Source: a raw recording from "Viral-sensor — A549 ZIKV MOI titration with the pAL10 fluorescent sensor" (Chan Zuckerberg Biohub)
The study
Live A549 human lung adenocarcinoma cells carrying the pAL10 fluorescent Zika-virus sensor were filmed on a Dragonfly confocal. The collection has one uninfected control well and wells given Zika virus at MOI 0.2, 1 or 5, with 16 fields per condition. Fields of one well can overlap, so they are not independent replicates.

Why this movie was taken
It is one field of the MOI 5 well, the highest dose in the titration. Left panel: fluorescence, white = pAL10 (GFP readout). From general knowledge, not the record, such sensors are built to be anchored in the endoplasmic reticulum and to be released to the nucleus if the viral protease cuts them. Right panel: label-free phase of the same field, one plane. 100 frames, 30 min apart, 0 to 49.5 h after the first frame; time since infection is not recorded. 0.412 µm per pixel. Fluorescence is a projection that may not span the cells' whole depth, at fixed contrast and gamma 0.7; the brightest parts can saturate. Bleaching, drift and focus were not corrected.

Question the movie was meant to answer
Does the sensor's brightness or location within cells change over time at this dose, in which cells and when, and does cell appearance in phase change?

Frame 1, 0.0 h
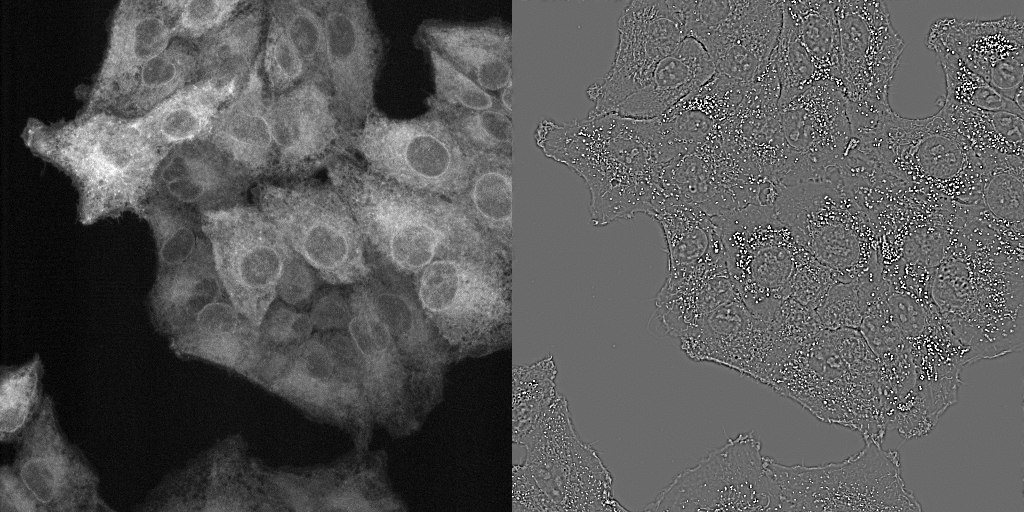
These A549 lung epithelial cells hold the pAL10 sensor where an ER-anchored reporter should sit. In most cells it fills the cytoplasm as a fine mesh, densest beside the nucleus, and outlines the nucleus with a sharp rim, because the nuclear envelope is continuous with the ER. Nuclear interiors are dimmer than the surrounding cytoplasm, although not empty; that faint signal could be ER above or below the nucleus caught in the projection, or a little free reporter.

Zika virus is known to translate its genome at the ER as one polyprotein, which the viral NS2B-NS3 protease helps cut on the cytosolic face of that membrane. Sensors of this type exploit that: cleavage should free the fluorescent part to enter the nucleus, so nuclear filling would report protease activity rather than viral entry.

No cell here shows clear nuclear accumulation, so protease activity is either absent or too low to detect. Brightness differs severalfold between neighbours, probably from uneven sensor expression, so each cell's nuclear-to-cytoplasmic contrast will say more than its brightness. In phase, the cells are spread, attached in islands with open substrate between them, and packed with perinuclear granules, probably lipid droplets and lysosome-related bodies. None is evidently rounding up or dying.

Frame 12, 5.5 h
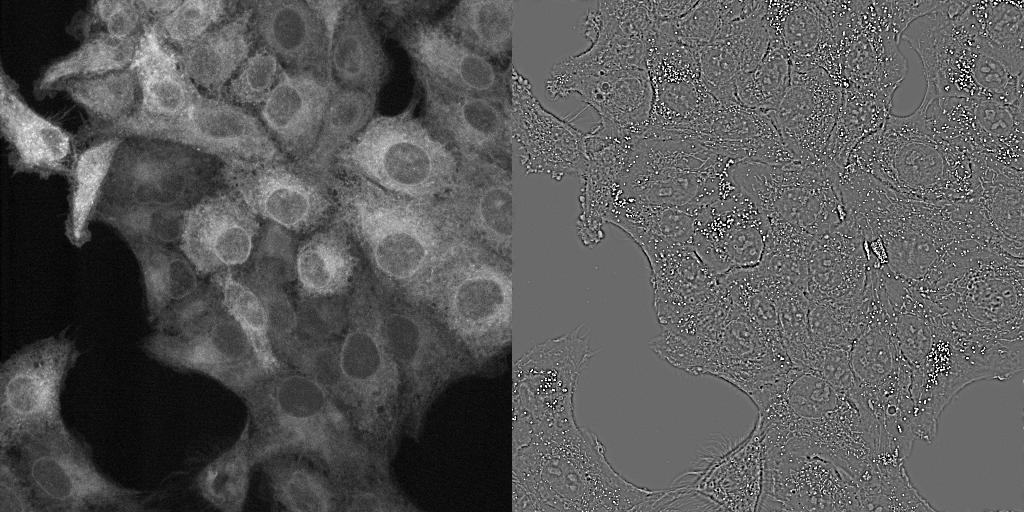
The infected-well population is still cycling and migrating, with the sensor held on the ER. One mid-island cell rounds up by 1 h, leaving retraction fibres and gathering its ER into a bright ring around a clear centre. By 2 h two smaller cells occupy its place, so this rounding was mitosis, not virus-induced death. A neighbour repeats the sequence between 2 and 3.5 h, and a two-lobed cell beside the upper gap at 3.5 h is in cytokinesis. The paired daughters respread with rimmed, dim nuclei, so their nuclear envelopes have re-formed without obvious trapping of reporter.

The bright cell at the island edge divides too. It narrows at 4.5 h, is a rounded, two-lobed body on a fan of retraction fibres at 5 h, and by 5.5 h two bright cells lie there, one of them a narrow wedge spreading along the gap.

Nuclei throughout the field darken and lighten together between frames, which suggests focus changes and favours overlying ER for the faint nuclear signal. No cell shows convincing protease activity yet.

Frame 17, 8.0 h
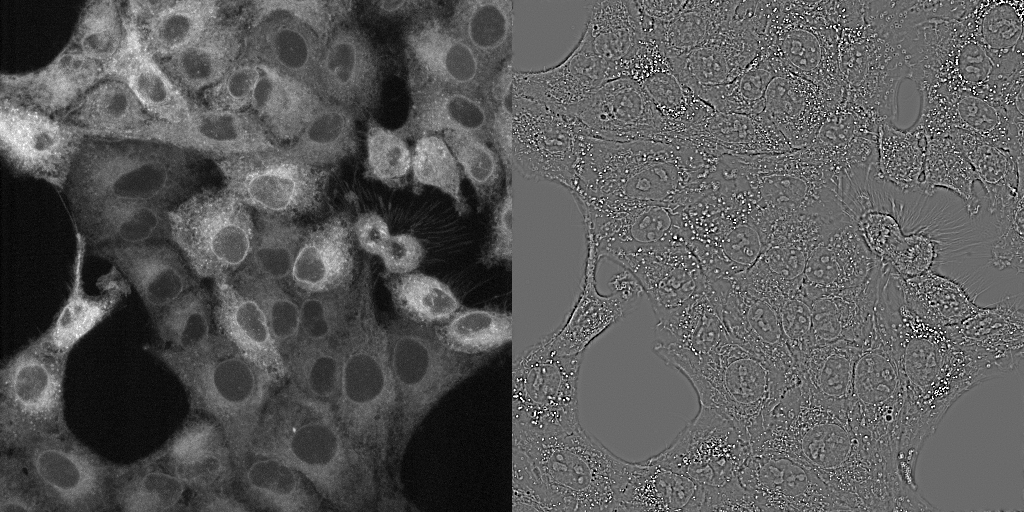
The infected-well cells are still completing the cell cycle, now in a local burst. Four bright neighbours on the island's right side, one at the field edge, round up and most visibly divide between 6.5 and 8 h. The lowest rounds by 6.5 h with ER excluded from its chromosome region, becomes two compact daughters by 7 h and respreads by 8 h with rimmed, dim nuclei. The upper cell goes from rounded at 7.5 h to paired daughters at 8 h, while the middle one is in cytokinesis, its two lobes joined at a waist. Similar brightness and timing suggest related cells, which is a guess. The opened space holds retraction fibres from their former footprints, so it reflects mitotic rounding rather than cell loss.

The wedge-shaped daughter at the left edge now has its own rimmed, dim nucleus and migrates down the gap edge away from its sister, drawn out into a thin tail that still points back to her.

Nuclei lighten and darken together again, without lasting filling: no detectable protease activity.

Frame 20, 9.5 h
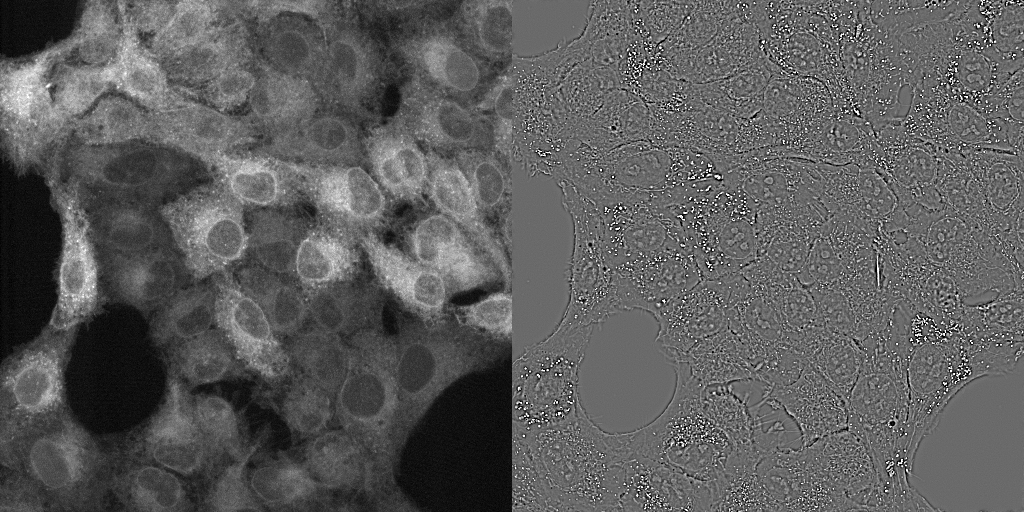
The burst of division is finishing among the bright cells and extending to dimmer ones. The bright cell in cytokinesis has produced two daughters that are spread apart by 8.5 h, refilling much of the opened space over their retraction fibres. By 9 h each daughter has a continuous reporter rim; one nucleus is deeply lobed and becomes rounder by 9.5 h, probably as the re-formed envelope expands. Lower in the island, two dim cells pull in at 9 h, with ragged, ER-poor centres and retraction fibres between them. By 9.5 h smaller cells lie near both sites, so both probably divided, although pairing the daughters is uncertain.

The wedge-shaped daughter retracts its thin tail by 8.5 h and broadens at its front, then elongates back along the island edge by 9.5 h, so it reverses its direction of migration.

Nuclei turn hazy at 8.5 h, clear at 9 h and hazy again at 9.5 h in many cells, so focus remains likelier than reporter release. Neither protease activity nor cell death is evident.

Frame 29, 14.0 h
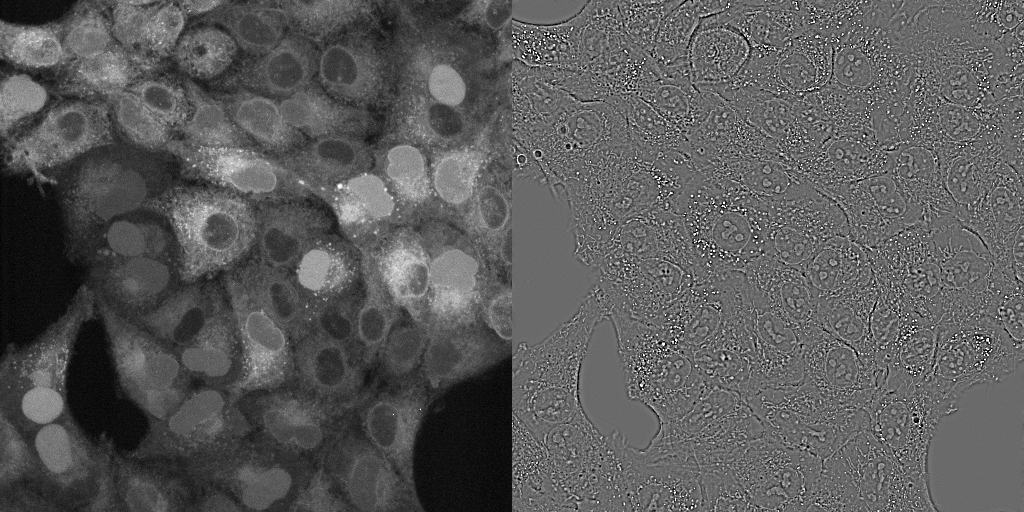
The viral protease has probably become active: sensor is now moving from the ER into nuclei, cell by cell. By 11 h, two cells at the lower-left island edge and one at upper right have evenly filled nuclei; a bright mid-island cell follows by about 12 h, and many more, bright and dim, by 14 h. Focus cannot explain this, because filled nuclei stay filled while neighbours remain dark and rimmed. Several fill while spread, without rounding, so mitotic envelope breakdown is not required. In the clearest cells the cytoplasmic mesh fades as the nucleus brightens, as expected if cleaved reporter leaves the ER.

Sensor level does not set the timing: a bright granular cell left of centre keeps a dim, rimmed nucleus, while dim neighbours fill. Staggered replication is a likely reason.

In phase, responding cells remain attached with visible nucleoli, so release precedes obvious damage. Other cells still round up, and at least one appears to be dividing at 11 h. The wedge-shaped cell migrates up the gap edge, trailing retraction fibres.

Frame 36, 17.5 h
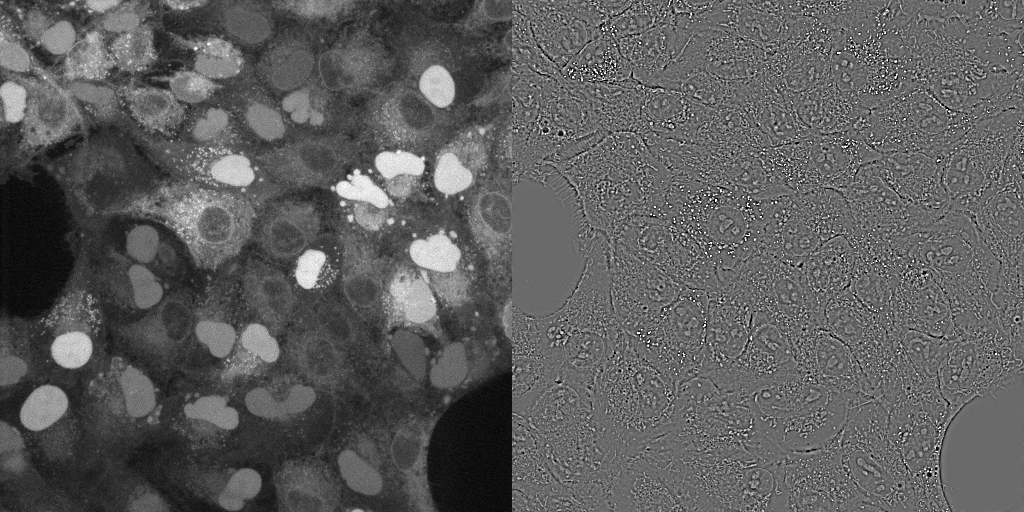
Viral protease activity is probably spreading and intensifying. Roughly two thirds of cells now hold reporter in the nucleus, and the early responders brighten further as their cytoplasmic mesh fades, leaving scattered puncta. The bright mid-right cell, still rimmed at 14 h, fills its nucleus by about 17 h. The granular cell left of centre stays rimmed and dim-nucleated, as do several neighbours, so conversion remains staggered.

Responding nuclei also change shape: many become indented or lobed, and one low in the island is a crescent around granular cytoplasm. In other work, Zika gathers ER into large perinuclear replication compartments (PMC10754076); such a mass could press on the nucleus, a probable cause here. Bright round bodies accumulate around the brightest nuclei; they could be remodelled ER, reporter aggregates or nuclear blebs.

Cells remain attached and motile, closing the lower-left gap by 17 h, and the rounded upper cell divides around 14.5 h. At 17.5 h a filled nucleus beside the remaining gap abruptly turns dark, perhaps through envelope breakdown before mitosis, though one frame cannot settle it.

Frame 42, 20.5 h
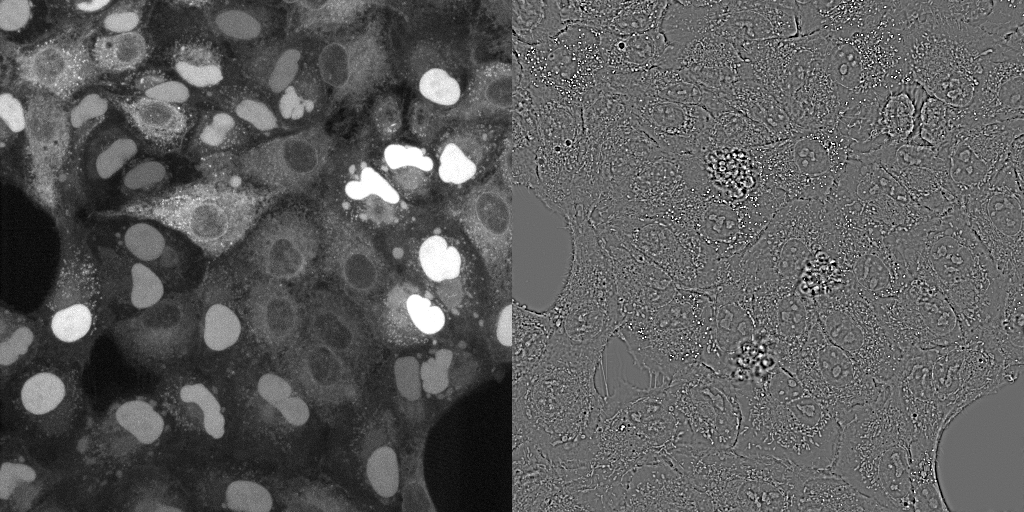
Some sensor-converted cells now die, the first clear deaths in this field. Two with filled nuclei and punctate cytoplasm look intact and attached at 19.5 h; by 20 h they have contracted into blebbing clusters with broken-up reporter, and a third collapses by 20.5 h. Such fast blebbing suggests apoptosis, which Zika is known to trigger in A549 cells. Reporter is then nearly gone from all three while the phase bodies remain, probably through membrane leakage, although lifting out of the imaged depth is possible. Other filled cells, some brighter, survive, so conversion does not set an immediate time of death.

The cell whose nucleus darkened at 17.5 h was indeed in mitosis: it rounds at 18–18.5 h and leaves two filled daughter nuclei by 19.5 h, so freed reporter re-enters the nucleus after division. An unconverted cell at upper right is probably dividing by 20.5 h. The granular cell left of centre elongates but stays rimmed and dim-nucleated, with no detectable protease activity.

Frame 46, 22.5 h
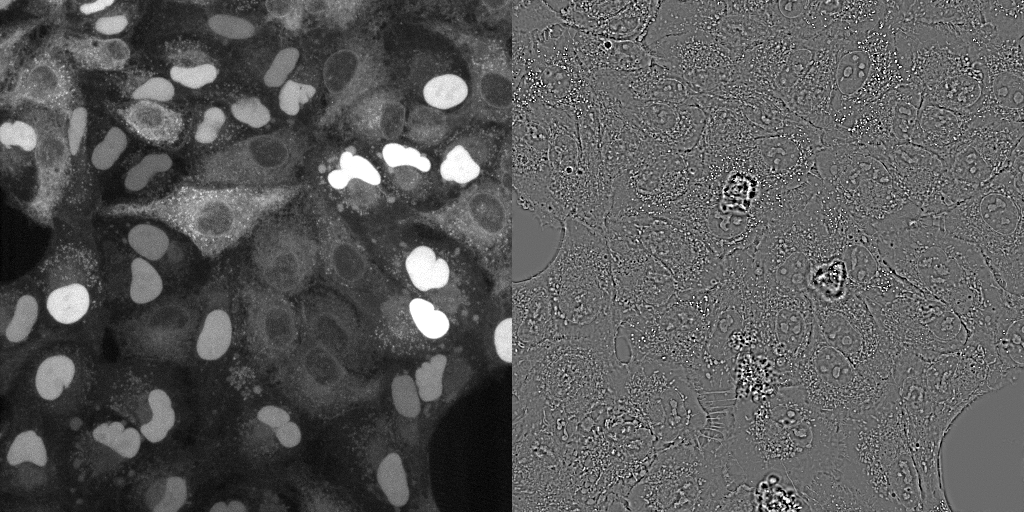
Nuclear deformation and death are advancing in sensor-converted cells, while the unconverted group hardly changes. Beside the closing lower-left gap, one filled nucleus goes from a smooth oval to notched by 21.5 h and scalloped by 22.5 h, and its rounder neighbour gains a notch. Their reporter stays inside, so the envelopes are bending without evident leakage, probably pressed by remodelled ER or vesicles.

A fourth converted cell, at the lower edge, has collapsed by 21 h and blebs at 21.5 h, its filled nucleus lost. Two of the earlier dead cells shrink into compact refractile bodies by 22.5 h; the third remains granular with only faint reporter fragments, in keeping with apoptosis and then membrane leakage.

The unconverted upper-right cell did divide, giving two rimmed, dim-nucleated daughters by 21 h. The granular cell and its unconverted neighbours still exclude reporter; their nuclei darken at 21 h and haze again at 22.5 h together, so focus explains this better than cleavage. Surviving cells spread into the small gap, nearly closing it.

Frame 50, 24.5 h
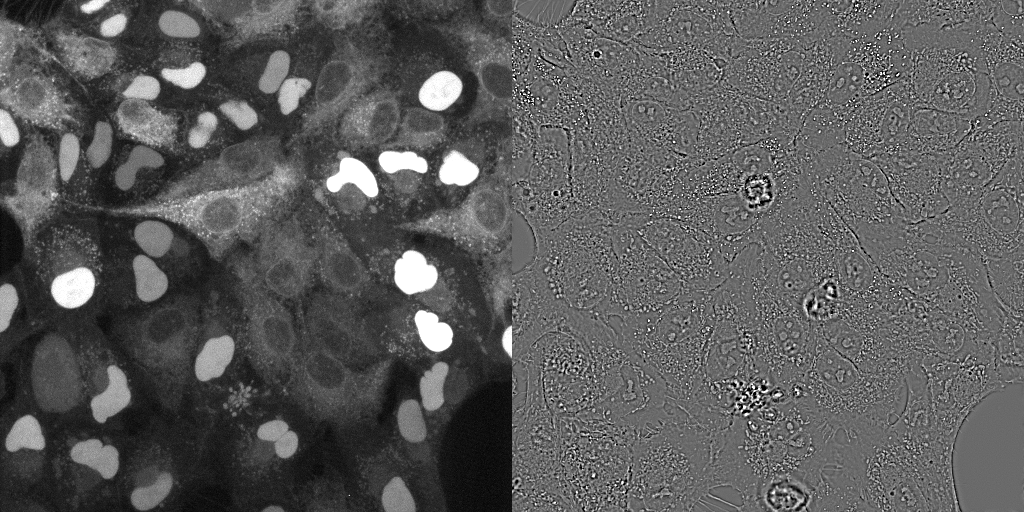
One sensor-converted cell beside the nearly closed lower-left gap loses its nuclear compartment. Its filled nucleus, notched at 22.5 h, is rounder by 23.5 h. At 24 h the reporter abruptly spreads, diluted and even, through a much larger part of the cell, and by 24.5 h this has contracted into a smooth oval, still larger and dimmer than the old nucleus. The nuclear envelope has therefore probably opened while the plasma membrane still holds the reporter. Entry into mitosis fits, as in the 17.5 h cell, but no chromosomes or daughters are clear, and virus-induced rupture before death remains possible because phase shows only a granular body, with no obvious blebbing.

Its scalloped and crescent-shaped neighbours keep their reporter, so such deformation does not by itself mean imminent rupture. The lower-edge dead cell compacts, while another corpse retains a cluster of reporter-bearing fragments. The granular cell draws out a long, thin process but stays unconverted: its rimmed nucleus darkens at 24 h and hazes at 24.5 h along with its neighbours', as focus would cause.

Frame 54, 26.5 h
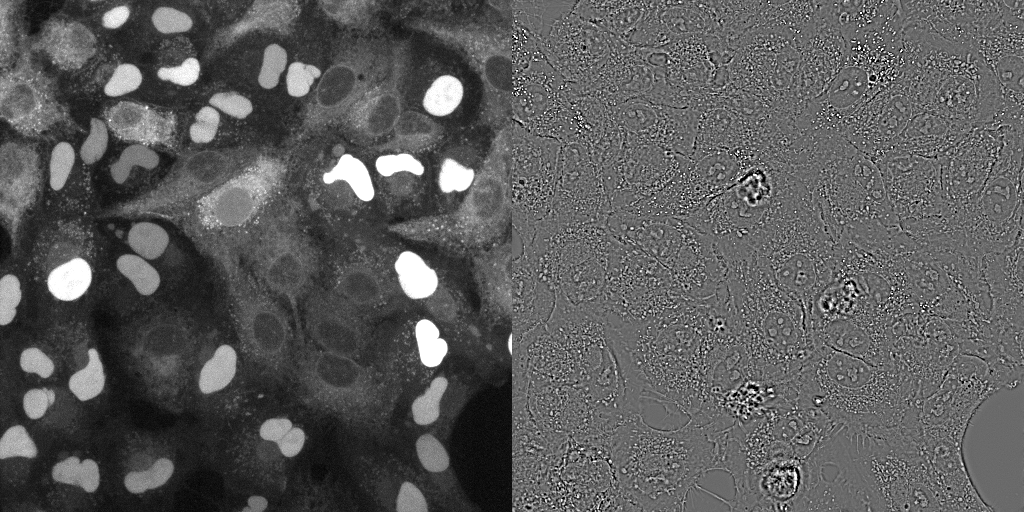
The converted cell beside the former lower-left gap was dividing: it splits into two dim lobes by 25 h, and by 25.5 h each daughter is spreading and concentrating reporter in a small nucleus. By 26 h both nuclei are well filled and the cytoplasm has largely cleared. This settles the 24 h question in favour of mitosis over virus-induced rupture. Such fast recovery suggests that nuclear import still works and that already freed reporter is reused, so it need not mean new cleavage. The lower daughter's nucleus carries small lobes by 26.5 h, perhaps from imperfect envelope re-formation or pressure from remodelled ER.

The long-resistant granular cell is now probably converting. Its nucleus is dark at 25 h but brightens through 26.5 h, even at 26 h while its neighbours' nuclei are dark, so focus alone cannot explain it. Its process also shortens. Bright cytoplasmic sensor remains, consistent with early, partial cleavage. Several neighbours stay rimmed, and one corpse loses most of its reporter fragments.

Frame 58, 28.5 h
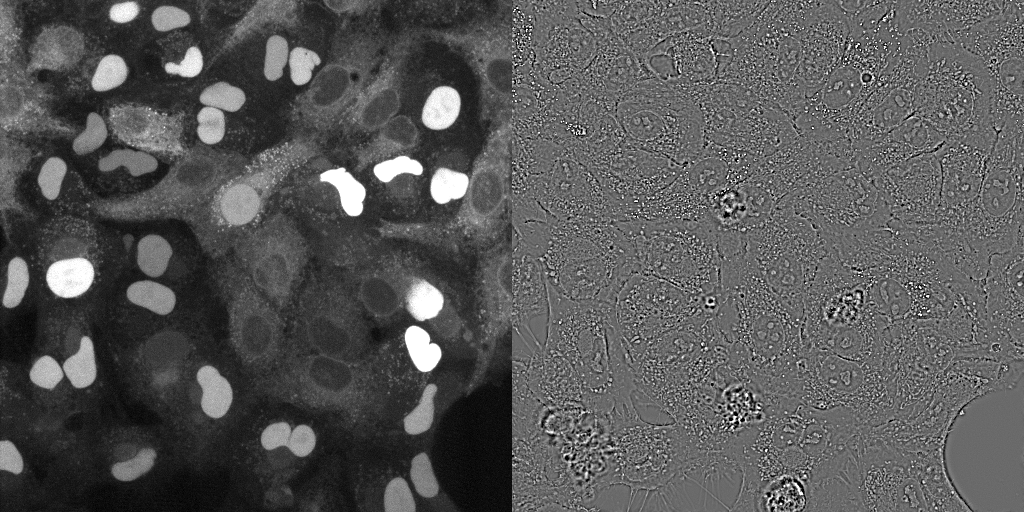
The converted daughter with the lobed nucleus dies less than two hours after its nucleus refilled. At 27 h its reporter floods the cytoplasm, leaving only a faint nucleus while the cell is still spread. By 27.5 h the cell is round and dimmer, by 28 h a small bright fragment remains, and by 28.5 h reporter is essentially gone and blebbing debris fills the site in phase. So soon after division, this is nuclear barrier failure early in death rather than another mitosis. Caspase damage to the nuclear lamina or pores is a probable cause, followed by plasma membrane leakage. Its sister stays filled. The adjacent cell with a two-lobed nucleus loses its reporter between 27.5 and 28 h, and the debris probably includes its corpse.

The granular cell has now converted: its nucleus brightens and rounds as its cytoplasm dims to puncta, consistent with ongoing sensor cleavage. One very bright nucleus on the right looks partly dimmed by 28.5 h, but only along the edge it shares with an unconverted neighbour's rimmed nucleus, so the two cells probably overlap and that edge lies out of the imaged depth. Several neighbours remain rimmed and unconverted.

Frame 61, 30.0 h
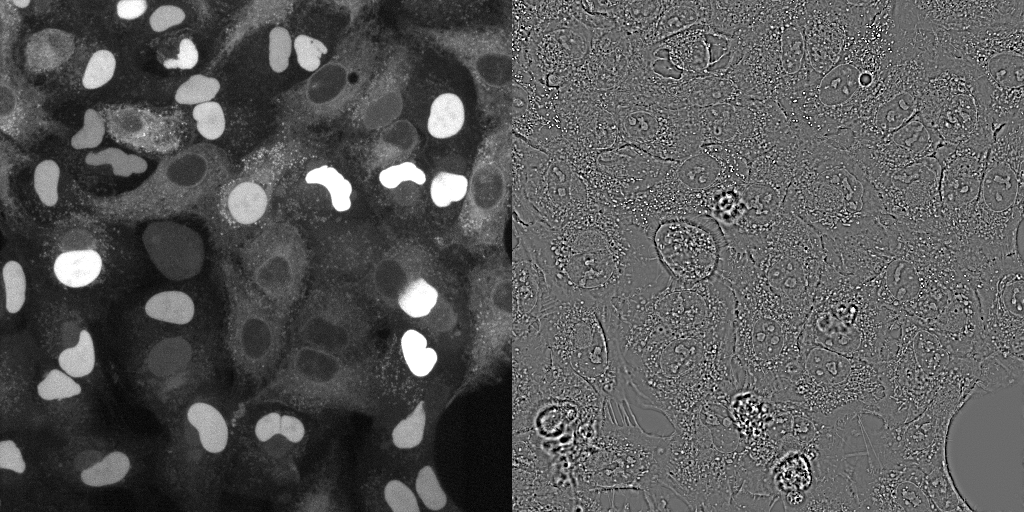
A sensor-converted cell left of centre, with a filled nucleus and a small satellite body, probably a micronucleus or bleb, loses its nuclear barrier. Its reporter is still confined at 29 h, spreads through the cell by 29.5 h leaving faint nuclear and satellite outlines, and is even by 30 h inside a smooth, rounded, phase-intact body. The nuclear barrier has therefore failed while the plasma membrane still holds reporter. Mitotic entry is somewhat favoured because there is no blebbing, but the cell that died at 27–28 h also passed through a flooded, rounded stage. Chromosomes or daughters, or else fragmentation, would decide it.

Conversion meanwhile continues. A dim cell below this one, rimmed until about 27.5 h, fills its nucleus evenly by 29–30 h while several neighbours remain rimmed and dim-nucleated, so focus cannot explain it and protease activity is probably only now detectable there. The formerly resistant granular cell continues losing cytoplasmic mesh, consistent with ongoing cleavage. The very bright right-hand nucleus keeps its reporter beside the nucleus it overlaps. The lower-left corpses shrink into compact debris.

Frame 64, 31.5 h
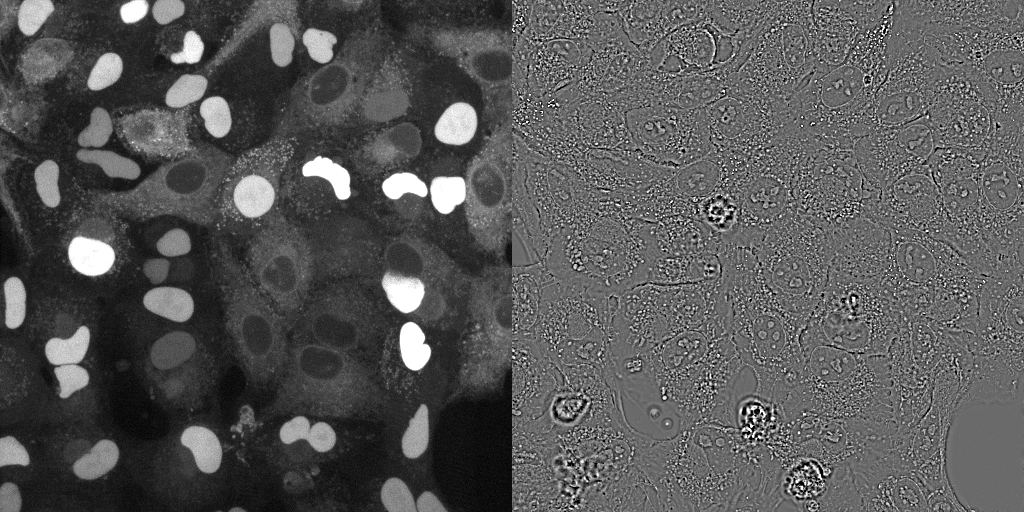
The flooded cell left of centre was entering mitosis, which settles the question left open at 30 h. By 30.5 h it has cleaved into two lobes in phase, with dim reporter throughout both. By 31 h each daughter has flattened and concentrated reporter in a small nucleus, and by 31.5 h the upper nucleus is larger and brighter. Nuclear import therefore still works in this infected-well cell, and reusing already freed reporter is enough to explain the refilling. The lower nucleus is smaller and dimmer, perhaps from unequal reporter sharing or slower envelope recovery. Dim rounded cytoplasmic zones sit beside both nuclei, as they do against other indented nuclei, possibly virus-remodelled ER.

The formerly resistant granular cell's nucleus brightens further over residual puncta, consistent with continuing cleavage. Of two dim cells right of upper centre, probably the sisters born unconverted at 20.5–21 h, the upper one fills its nucleus steadily and by 31.5 h exceeds its fading cytoplasm, a new conversion. The lower nucleus is still darker than the mesh beside it, so even sisters convert at different times. Several neighbours stay rimmed. The two-lobed lower nucleus deepens its cleft but keeps its reporter. No new death is clear.

